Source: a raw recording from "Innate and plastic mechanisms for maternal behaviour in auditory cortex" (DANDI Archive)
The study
Mouse pups away from the nest emit ultrasonic distress calls, and virgin females can learn to retrieve them while co-housed with a mother and litter. The authors imaged calcium in auditory cortex neurons of female mice during tones, recorded pup calls and calls morphed to be faster or slower. They ask how much of the cortex's sensitivity to calls is innate, and how experience and oxytocin shape it.

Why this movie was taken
It is one of many recordings, not chosen for what it shows, and may be uneventful. This virgin was co-housed with a mother and litter; in that period slowed calls were played while her oxytocin neurons were inhibited with halorhodopsin. Imaging was 24 h after her first retrieval. Tempo-morphed calls (changed interval between syllables) were played during the recording, but sound times are not stored. In vivo two-photon imaging, one grey panel: synapsin-driven GCaMP6f in neurons, brighter as calcium rises with firing. The clip is 59.14 s (232 frames, about 0.26 s apart) from raw frames 1151-1384 of 2020, with a 3-frame (0.8 s) running mean, slight smoothing and fixed contrast. Motion and bleaching are uncorrected; scale is not recorded; orientation may be rotated or mirrored.

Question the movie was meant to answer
Do auditory cortex neurons in this animal respond to pup calls of different tempo, and if so, which cells and how?

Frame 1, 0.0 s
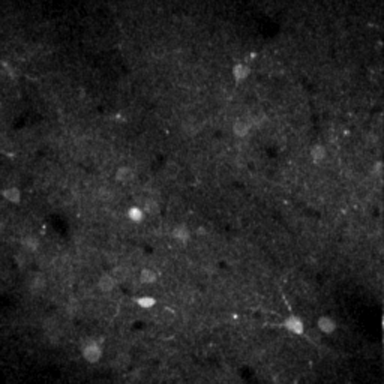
Neurons in the auditory cortex of this co-housed virgin turn sound into spikes, and each burst of spikes opens calcium channels, so GCaMP6f brightens within a fraction of a second and fades over roughly a second. Pyramidal cells carry the call signal through recurrent excitation, while inhibitory interneurons sharpen its timing. That balance probably sets which syllable intervals a cell accepts, and other work shows that oxytocin can shift it during maternal experience. The recording probes whether cells follow calls at altered tempo, one day after her first retrieval.

The network looks mostly quiet now: a sparse set of somata sits just above a dim neuropil of fine axons and dendrites, and unlabelled dark gaps are probably blood vessels or unlabelled cell bodies. Three neurons stand out: a compact round one, a spindle-shaped one, and a multipolar one whose beaded dendrites are visible. Synapsin drives expression in excitatory and inhibitory cells alike, so the beaded and spindle shapes only hint at interneurons. Their brightness could mean ongoing firing, but also high indicator expression or, for the round cell, chronically raised calcium in an unhealthy neuron. One frame cannot separate these; rapid rises and decays would reveal firing.

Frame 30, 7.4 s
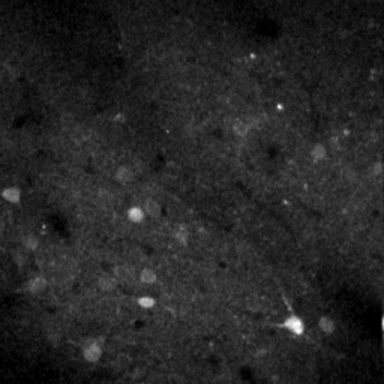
Neurons here fire one after another within a few seconds rather than as one synchronous wave. A pale soma in the upper right flares for about half a second near 4.4 s, and the triangular cell at the left edge climbs from 3.8 to 4.9 s. The triangular cell then takes about 2.6 s to lose half its extra calcium. Virally expressed GCaMP6f halves in about 0.35 s after a visual response in other cortex [PMC4177405], so trailing spikes probably prolong the decay. Its dark centre at the peak shows that GCaMP is excluded from the nucleus, a sign of healthy expression. Another pale soma, near the top, fades within the first 1.5 s, probably the tail of an earlier burst.

The multipolar neuron dims to about 4.1 s, then its soma and long dendrites brighten together. The dendrites peak by 5.9 s and fade while the soma is still at its maximum, as expected if spikes invade thin branches that clear calcium faster. A soma below the triangular cell rises over the same two seconds. Around 2.5 s a spray of fine branches in the upper right lights briefly, probably one dendritic arbor. The round and spindle cells show no clear transients. Without sound times, none of this can be assigned to calls.

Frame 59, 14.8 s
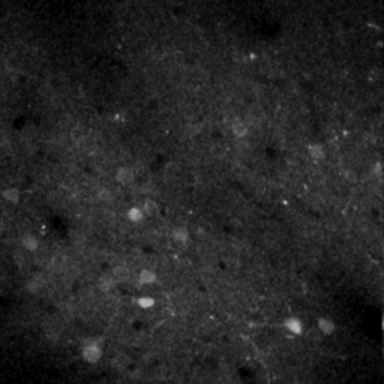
The neuron just above the spindle cell fires a brief burst: it brightens from 7.4 to 8.2 s, mostly in a cytoplasmic ring around a darker nucleus, loses half the rise in about a second, and still holds roughly a third of it at 10.0 s. Its immediate neighbours do not join in, so the shared drive is weak or only this cell crossed threshold. The triangular left-edge neuron rises again from 7.7 to 8.7 s before its earlier burst has fully decayed, then declines through 11.3 s, so it fired a second time.

The multipolar neuron loses calcium over several seconds, soma and upper dendrite together, which suggests its firing slowed gradually. The round cell also dims by about 12 s while the spindle cell holds steady, making permanently raised calcium less likely for the round one. Branching processes below the multipolar cell reappear at 13.6 s where they had lit near 3.3 s, which fits repeated calcium in the same branches, although a slight focus shift could help. No call response can be assigned.

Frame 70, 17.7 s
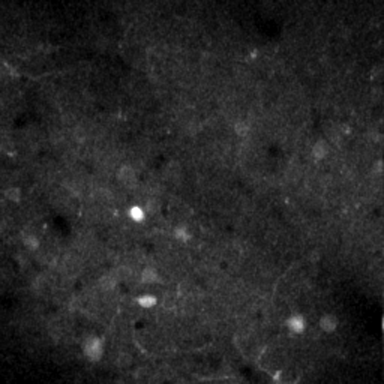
The round neuron fires a strong burst, almost certainly many spikes in quick succession. Its GCaMP6f signal climbs from baseline at 15.4 s to the display ceiling by 16.4 s, and the soma is still very bright at 17.7 s. This is its first clear transient, so the earlier idea of an unhealthy cell with chronically raised calcium now looks wrong. The ceiling hides both the true peak and the start of decay.

Thin processes on both sides of the soma light up with it from 15.9 s, are clearest at 16.1–16.6 s and are mostly gone by 17.2 s. The tissue is still steady in depth then, so they are probably its dendrites, invaded by back-propagating spikes and clearing calcium faster because of their large surface for their volume. Not all of them can be traced to the soma.

A rounder neuron below the triangular one, with a process trailing from it, gives a small burst just before, peaking near 15.4 s. The ring-shaped neighbour and the spindle cell do not join in. From about 17.5 s the plane does shift in depth: the multipolar neuron's lateral dendrite vanishes and other branches appear elsewhere. Whether a call triggered either burst is unknown.

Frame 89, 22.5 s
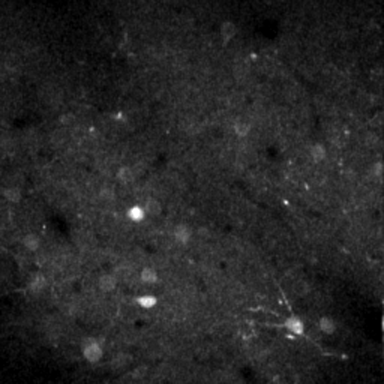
The multipolar neuron starts a burst at the end of this interval, after an earlier depth shift has settled. From about 17.7 to 20 s the tissue sits at a different depth: the lower-left neuron gains a long upper process, the round soma looks smaller, and curved processes below the multipolar neuron come and go. Little in those two seconds can be read as firing.

By about 21 s the plane is back. The multipolar neuron's upper dendrite then begins to brighten at 21.8–22.0 s and its soma follows from 22.3 s, with several branches clearly joined to it by 22.5 s. A soma beneath the two left-edge neurons rises over the same second. With the tissue steady, calcium entering soma and dendrites together explains this better than refocusing; the slight dendritic lead could mean synaptic input arriving before the spikes, or only that thin branches change faster. Tortuous beaded processes beside the cell, visible from 19.2 s, may be axons or dendrites of other cells.

The round neuron stays near the display ceiling, and its unclipped margin rises again around 20–21 s, so it probably fires more spikes after its first burst. No tempo response can be inferred.

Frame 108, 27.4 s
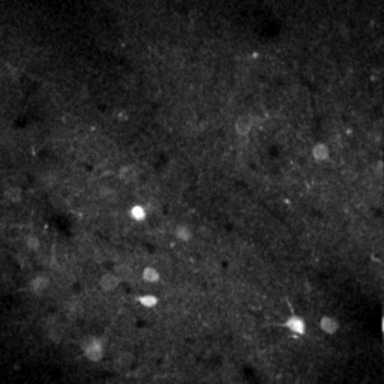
The network passes from separate bursts to a cluster of activity: several cells raise their calcium within about a second near 26.5 s. First the multipolar neuron's soma and branches brighten together, peaking by 24.3 s. The cell above the spindle neuron then fires its second clear burst, its cytoplasmic ring flaring from 23.8 to 24.6 s and losing half the rise by about 26 s. The spindle cell beside it does not flare, so refocusing is an unlikely cause. Most of the multipolar cell's branches fade by 25.9 s while the soma stays bright, as expected if spikes invaded thin dendrites that clear calcium faster.

Between 25.6 and 27.1 s the cell beside the multipolar neuron flares with a bright rim, the round neuron jumps back to the display ceiling after sagging below it, and the upper-right soma brightens. Fine processes radiating in the upper right light at 25.9–26.9 s in the same pattern as near 2.5 s, so they are probably one neuron's dendritic arbor.

The brain slips slightly sideways at that moment, which can alter brightness a little but hardly flares of this size. The cluster could follow a sound, a body movement or a shared spontaneous input; without sound times no preference can be assigned.

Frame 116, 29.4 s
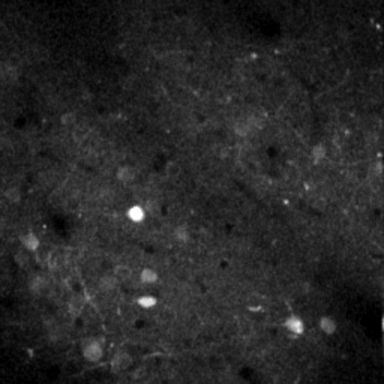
Two neurons and the round cell begin to fire within about half a second of each other near 29.2 s, after a depth shift has ended. The shift comes first, from about 27.2 to 28.7 s: the multipolar soma swells toward the display ceiling and then drops too abruptly for GCaMP6f decay, so that change is mostly focus. The upper-right neuron and the cell above the spindle neuron dim from 27.6 s, and ordinary calcium clearance fits both.

At 29.2–29.4 s the plane is back at its usual depth. The rounder neuron with a trailing process, below the triangular one, brightens; the triangular cell itself stays dim. The lower-left neuron's neighbour begins to appear as branching processes light beside it, and the round neuron's margin brightens again. With the tissue steady, nearly simultaneous spiking and dendritic calcium explain this better than refocusing. Shared synaptic input could drive it, although most other somata stay quiet. Faint branches return in the upper right at the same moment.

A short curved process beside the multipolar cell brightens gradually from 28.2 s, perhaps calcium in an axon or dendrite. Nothing here can be tied to call tempo.

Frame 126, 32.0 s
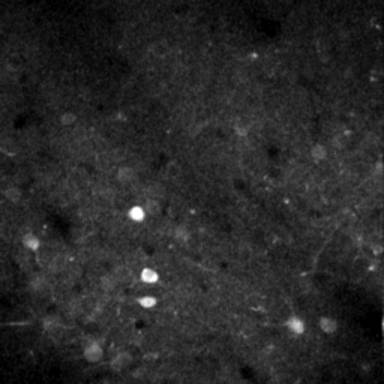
The neuron above the spindle cell fires its third and strongest burst so far. Its soma is dim at 30.2 s, bright by 30.7 s and close to the display ceiling at 31.0–31.5 s, with a cytoplasmic ring around a darker nucleus. At 32.0 s it is still bright, so spiking probably continued beyond the first volley. Fine processes beside it at 30.7 s are mostly lost by 31.2 s; they may be its dendrites clearing calcium faster than the soma. The spindle cell does not brighten, so firing explains the rise better than focus.

Just before, the lower-left neuron's neighbour finishes a smaller burst, its soma peaking near 30.2 s. The long forked dendrite beside it is bright with it and fades by 30.7 s, so it is probably that cell's own dendrite. A small sideways slip of the tissue at 30.7 s may sharpen the change, including the loss of the twisted process by the multipolar neuron. The round cell's margin climbs to a new peak at about 30.7 s, so it is firing again rather than only holding at the ceiling.

The bursts above the spindle cell, near 8.2, 24.6 and 31 s, could be call-driven or spontaneous; without sound times, no tempo preference follows.

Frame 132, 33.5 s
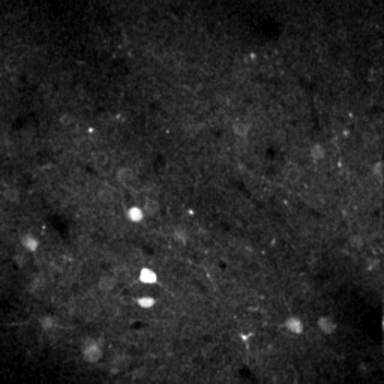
The neuron above the spindle cell keeps firing, and a second cell joins it. Its calcium dips slightly near 31.9 s and then climbs further, peaking at about 33.5 s, so this episode has lasted about 3 s, far beyond one brief volley. Its darker centre fills in between 32.5 and 33.5 s. That could be cytoplasm above and below the nucleus pushing the whole soma to the display ceiling, and it need not mean that GCaMP has entered the nucleus. Thin dendrites leave both lower corners of the soma from about 32.5 s, consistent with spikes invading them.

The rounder neuron with the trailing process, below the triangular one, fires a clear burst at the start of this interval. It peaks at 32.5 s at over three times its quiet level and is fading by 33.5 s, soma and process together. Its overlap with the other burst could reflect shared input or chance.

A forked process left of the multipolar neuron appears by 32.8 s and brightens to 33.5 s while the tissue holds its depth, so local calcium at a dendritic branch point is likely. The multipolar soma dims slightly. Prolonged firing could reflect repeated syllables or spontaneous bursting; sound times are needed to tell.

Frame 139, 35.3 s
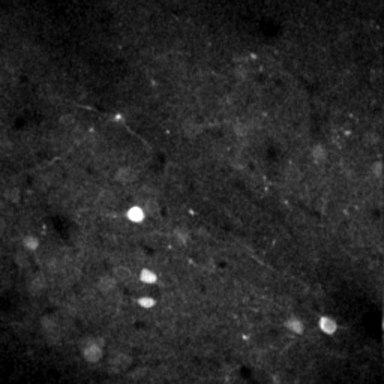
The neuron beside the multipolar cell starts its second clear calcium rise, after its flare near 26.6 s, as the cell above the spindle neuron winds down. Dim through 34.3 s, its soma climbs steadily from 34.8 to 35.3 s, with a bright cytoplasmic rim around a darker nucleus and a short process leaving its far side. This climb suggests successive spikes adding calcium faster than it is cleared. The cell above the spindle neuron leaves the display ceiling after 34.3 s, so its long episode has probably ended, while the spindle cell stays nearly steady.

The round neuron also fires again: its core is clipped, but its unclipped margin rises by about two thirds from 33.8 s to the end of the interval. A beaded process above it lights at 34.8 s, and a long diagonal process, visible by 35.1 s, points toward the newly active soma without a visible connection. The tissue holds its depth here, so these are more likely calcium in dendrites or axons than refocusing. The forked process and multipolar soma fade meanwhile. The handover does not show that one cell drove the other, or that a call did.

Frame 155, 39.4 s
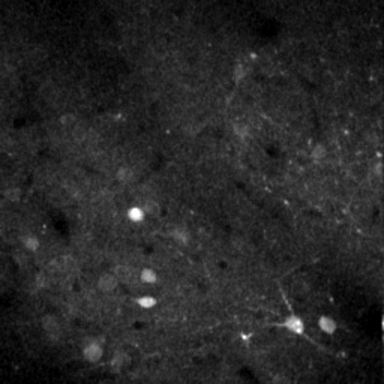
The multipolar neuron fires a burst late in this interval, after its neighbour and the cell above the spindle neuron have begun to quieten. Its soma and upper dendrite begin to rise together at about 38.7 s and brighten sharply by 39.4 s as dendrites extend from several sides. The tissue holds its depth, so spikes invading the dendrites explain this joint rise better than refocusing. The small forked process beside the cell returns a little earlier, by 38.1 s, so local input may have come first.

The pale soma near the top, which faded at the start of the movie, begins to fire over the same half second and sends out one descending process by 39.4 s. The shared timing could reflect common input or chance.

The cell beside the multipolar neuron peaks near 35.8 s and takes about 2.6 s to lose half its rise, while the cell above the spindle neuron keeps fading; calcium clearance with little further spiking fits both. The round neuron's margin peaks at about 35.6 s and declines from then on, so its latest burst is also decaying, and its core slips below the display ceiling by 39.4 s.

A beaded process right of the round cell brightens at 36.1–36.6 s and fades by 38.1 s, perhaps a brief axonal or dendritic calcium event. No tempo response can be assigned.

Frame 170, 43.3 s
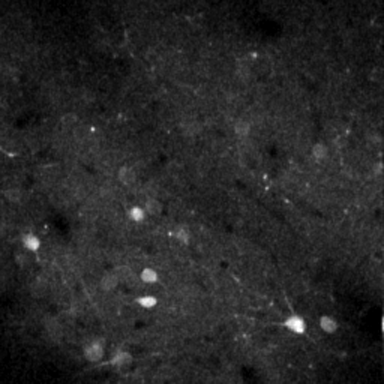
The rounder neuron with the trailing process, below the triangular one, fires a burst; the triangular cell itself stays dim. Its soma begins to rise with its process at 42.0 s and peaks at 42.8 s at about four times its quiet level. The plane moves little in depth as it rises, so firing explains it. The neuron above the spindle cell gains calcium more modestly over the same half second, and the multipolar neuron, dimming since 40.5 s, rises again to 42.8 s. Three cells in under a second could share input, but chance is not excluded. The spindle cell brightens only slowly.

Earlier, widespread thin processes light at 39.9 s while the tissue is steady. They belong to cells firing then: the multipolar neuron, whose long side dendrite stretches far across the field, the lower-left neuron's neighbour with its forked dendrite, and the pale soma near the top. Most fade within a second or two as the somata stay brighter, as expected for thin branches. The pale top soma gives a second, smaller burst near 41.5 s.

The round neuron dims gradually over about four seconds. Its neighbours also take seconds to clear a strong burst, so decay with a few trailing spikes is enough to explain this. No tempo response can be assigned.

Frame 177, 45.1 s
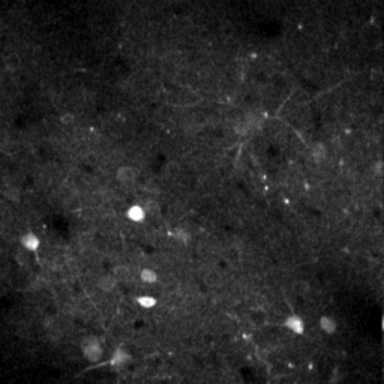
The round neuron fires a new burst as a dendritic arbor in the upper right lights up with it. The round cell sinks to its lowest level since 15 s, then rises from 44.0 s and reaches the display ceiling by 45.1 s, a speed that suits GCaMP6f reporting several quick spikes. The tissue holds its depth until about 45.1 s, so refocusing does not explain this rise, and the slow dimming since 39 s was probably true calcium clearance.

In the upper right, branched processes appear at 44.3–44.5 s, are brightest at 44.8–45.1 s, and converge on one hub in the same pattern seen near 2.5 and 26.4 s. A recurring, fixed pattern points to one neuron's dendrites filling repeatedly, by back-propagating spikes or a dendritic calcium spike. The hub's own soma is not clear and may lie outside the plane.

The lower-left neuron's neighbour gains calcium from 43 s along with its long dendrites, and the neuron with the trailing process brightens again after 44.3 s. The spindle cell has brightened enough to show a dark centre, probably its nucleus, inside a bright rim. The multipolar neuron and the cell above the spindle neuron fade slowly. No call response can be assigned.

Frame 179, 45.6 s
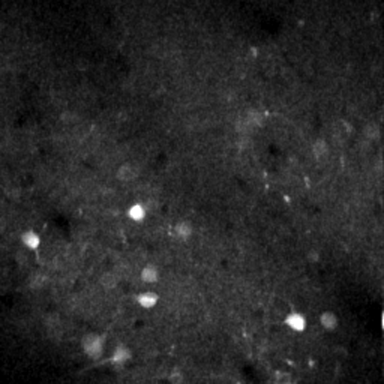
The tissue moves through the imaging plane in this half second, so the plane now samples these neurons at a different depth, and little here can be read as firing. The branched processes in the upper right fade by 45.3 s and are nearly gone by 45.6 s. Thin processes around the multipolar cell and elsewhere are lost in the same interval, while several somata become rounder or clearer, including the one to the right of the round neuron. Calcium clearance from dendrites would not make unrelated somata emerge, so the arbor's disappearance is partly a change of plane. Its appearance came before the movement, so a burst still explains its rise.

The multipolar soma enlarges and returns to the display ceiling as its dendrites fade. The plane passing through a thicker part of the cell explains this best, though added spikes are possible. The spindle cell's banded look and the doubled small puncta probably come from averaging displaced frames. The round cell stays at the ceiling, so its calcium cannot be followed.

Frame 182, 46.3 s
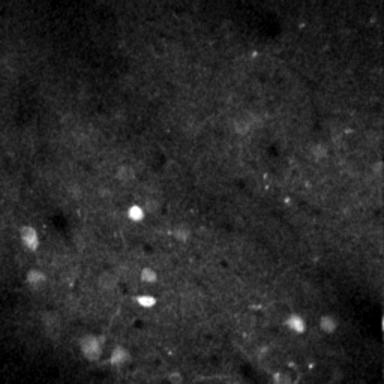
The brain is still displaced relative to the imaging plane, so these neurons are being sampled at another depth rather than clearly changing their firing. The neuron with the trailing process, below the triangular one, turns from a compact soma into a larger, dimmer oval without its process. A soma below it, barely visible at 45.6 s, emerges by 45.8 s and persists. A burst could brighten that cell, as it did near 6 and 24 s, but its sudden appearance as its neighbour changes outline favours the depth shift here.

The multipolar neuron leaves the display ceiling mainly between 46.1 and 46.3 s and loses its upper process. Most of this drop within a single frame step looks too abrupt for GCaMP6f decay alone, especially after a 0.8 s average, so the earlier brightening was probably mostly focus too.

The spindle cell loses its blurred band and becomes compact again, with the dark centre that probably marks its nucleus. The round cell stays at the ceiling, leaving its firing unresolved, and no tempo response can be inferred.

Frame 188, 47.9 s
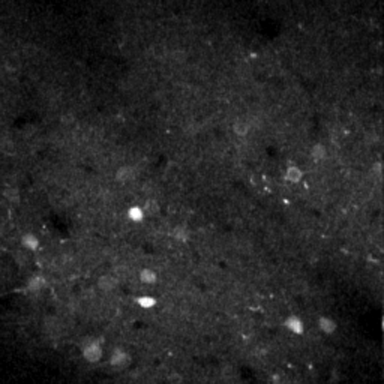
A neuron in the upper right fires a burst once the tissue has settled. Its soma is absent at 46.3 s and faint at 46.6 s, then climbs to a clear cytoplasmic ring around a dark nucleus by 47.1–47.4 s and is still visible at 47.9 s. The plane is back at its usual depth by 46.6 s, so successive spikes loading calcium fit better than refocusing. Bright puncta around it may be cross-sections of its dendrites or unrelated axons.

The neuron with the trailing process recovers its compact soma and process by 46.6 s, so its large oval form was a passing depth effect, not a change in firing. The soma below it dips as the plane returns, then brightens again from 46.6 to 47.9 s with long dendrites on several sides. On a steady plane this means real calcium: the cell is probably firing, and the same dendrites lit with its soma near 24 s.

The round cell's core stays near the ceiling while its margin dims, so its calcium is probably clearing. Both new bursts could be call-driven or spontaneous.

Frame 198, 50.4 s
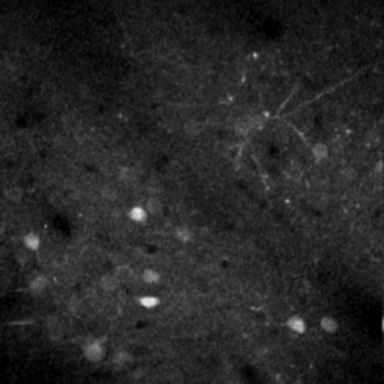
A neuron in the upper right fills much of its dendritic tree with calcium at the end of this interval. Several branches, absent at 49.7 s, radiate from one hub by 50.4 s, in the same pattern that lit near 2.5, 26.4 and 44.8 s. Spikes spreading back into the dendrites, or a dendritic calcium spike, could light the branches together. The soma is not clear and may lie outside the plane; the ring-shaped soma closest to the hub barely brightens. The tissue slips sideways at this moment but keeps its depth, and a fixed pattern that returns four times favours calcium in one neuron over chance refocusing.

The neuron with the trailing process, below the triangular one, also gains a little calcium from 49.7 to 50.4 s, perhaps through shared input or an effect of the movement. The ring-shaped neuron that fired at 47 s fades into the neuropil by about 49.2 s, consistent with calcium clearance after a short burst. Its neighbouring puncta outlast it, so they are less likely to be its dendrites.

The round neuron slips steadily below the ceiling until about 50.2 s, as expected for clearance after its last burst. Call tempo remains untested.

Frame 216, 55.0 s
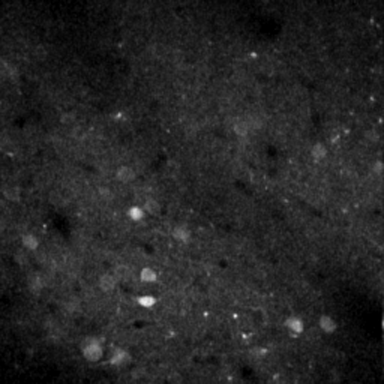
A neuron beside the lower-left cell probably fires a burst as the upper-right arbor clears its calcium. The burst cell's soma brightens from 51.2 to 52.7 s, when processes extend from both sides; most fade by 53.5 s while the soma outlasts them. Spikes invading dendrites, followed by faster clearance in thin branches, would fit. Separate branches left of the multipolar neuron rise and fade over the same period, so shared input or a slight depth shift may contribute, although the spindle cell keeps its shape.

The upper-right arbor fades over about 1.5 s, as expected for GCaMP6f after brief activity, but its left branches strengthen as a right one weakens, so focus is not excluded. A thin process through a bright punctum peaks near 52 s, perhaps a passing dendrite or axon.

The round neuron returns to the ceiling, then dims after 53.5 s; the cell above the spindle neuron gains calcium modestly by 54.3 s. Whether these staggered changes follow calls remains unknown.

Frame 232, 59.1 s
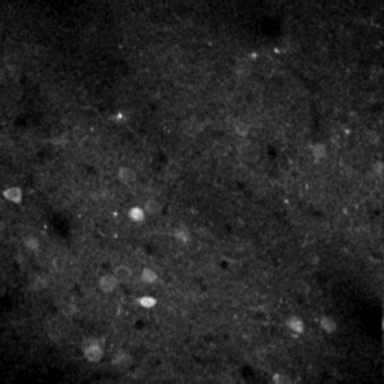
The triangular left-edge neuron fires another burst as the movie ends. Its soma is dim until 56.3 s, rises slightly at 57.1 s, slips back by 57.9 s, then jumps by 58.4 s to a bright cytoplasmic ring around a darker nucleus that persists at 59.1 s. The spindle cell holds its shape and the plane keeps its depth, so spikes loading calcium fit better than refocusing, although the tissue slips sideways as the jump occurs; the small first rise may be a weaker volley. The pale soma near the top fires over the preceding second, peaking near 58.1 s.

The round neuron brightens from 55.0 to 55.8 s and dims by 57.1 s, compatible with a short burst. A thin process pointing toward it is clearest at 56.3–57.1 s, after the somatic peak, so it is poor evidence for spikes invading that cell's dendrites. A branch above it follows a similar course and both are lost by 57.9 s, perhaps brief calcium in other cells' processes.

A faint ring-shaped soma sharpens near the cell above the spindle neuron, from weak firing or slight movement. The movie shows staggered, partly clustered and cell-specific activity, but without sound times it cannot show tempo tuning.

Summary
Auditory cortex neurons convert synaptic input into spikes, which open calcium channels and brighten GCaMP6f; calcium then clears, and strong bursts here took about 1 to 3 s to fall by half. A sparse set of cells fired at staggered times, sometimes clustering within a second, as near 26.5, 29.3 and 42 s. The round neuron fired a strong burst at 15.4–16.4 s that also lit its dendrites, then rose again near 26.5, 30, 35, 45, 51 and 55.8 s, so its long stay near the display ceiling was a series of bursts. The neuron above the spindle cell burst near 8.2 and 24.6 s and for longer from 30.7 to about 34 s. The multipolar cell's neighbour rose near 26.9 and 35.8 s. The triangular neuron burst near 4.9, 8.7 and 58.4 s. The bursts near 32.5 and 42.8 s belong to a separate neuron with a trailing process below it. The spindle cell changed slowly, by less than twofold.

The tissue left its usual depth near 17.7–20, 27.2–28.7 and 45.3–46.3 s. At other times most lit processes matched firing somata, such as the multipolar cell's dendrites at 5, 23 and 40 s.

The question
This movie does not answer it. Cells clearly change activity: the one above the spindle neuron is dim at 0.0 s and reaches nearly four times its quiet level at 33.5 s, and the triangular cell is bright only near the start and end. Without sound times, call responses cannot be told from spontaneous or movement-related firing, and no burst can be linked to a tempo. One animal and 59 s cannot show effects of experience or oxytocin inhibition. Stimulus times, repeated trials at each tempo, a record of body movement and motion-corrected traces would be needed.

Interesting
1. An upper-right arbor lit in the same pattern near 2.5, 26.4, 44.8 and 50.6 s, without a clear soma and mostly without a depth change. Back-propagating spikes or dendritic calcium spikes could do this. I am fairly confident that it is one neuron's dendrites, but not of the mechanism. Fast imaging of soma and dendrites at two depths would separate the two.

2. The neuron with the trailing process and the lower-left neuron's neighbour were often bright together (correlation 0.71, more than any time-shifted comparison). Shared input or a connection could explain it. Confidence is moderate to low, because part of this comes from one active period that includes the 45–46 s shift. By contrast, the multipolar neuron and its neighbour showed no inverse relation overall (correlation −0.03). Longer recordings and paired stimulation would test for coupling.

3. Calcium rises tended to coincide with small movements of the tissue (correlation about 0.2 to 0.35). A similar link appeared in another field from this mouse but not in a second recording of this field. Brief body twitches modulate auditory cortex in other work [PMC13326863], so arousal may drive some bursts, and displacement itself can mimic brightening. Confidence is low. Video of the face and body with a calcium-independent reference label would test it.

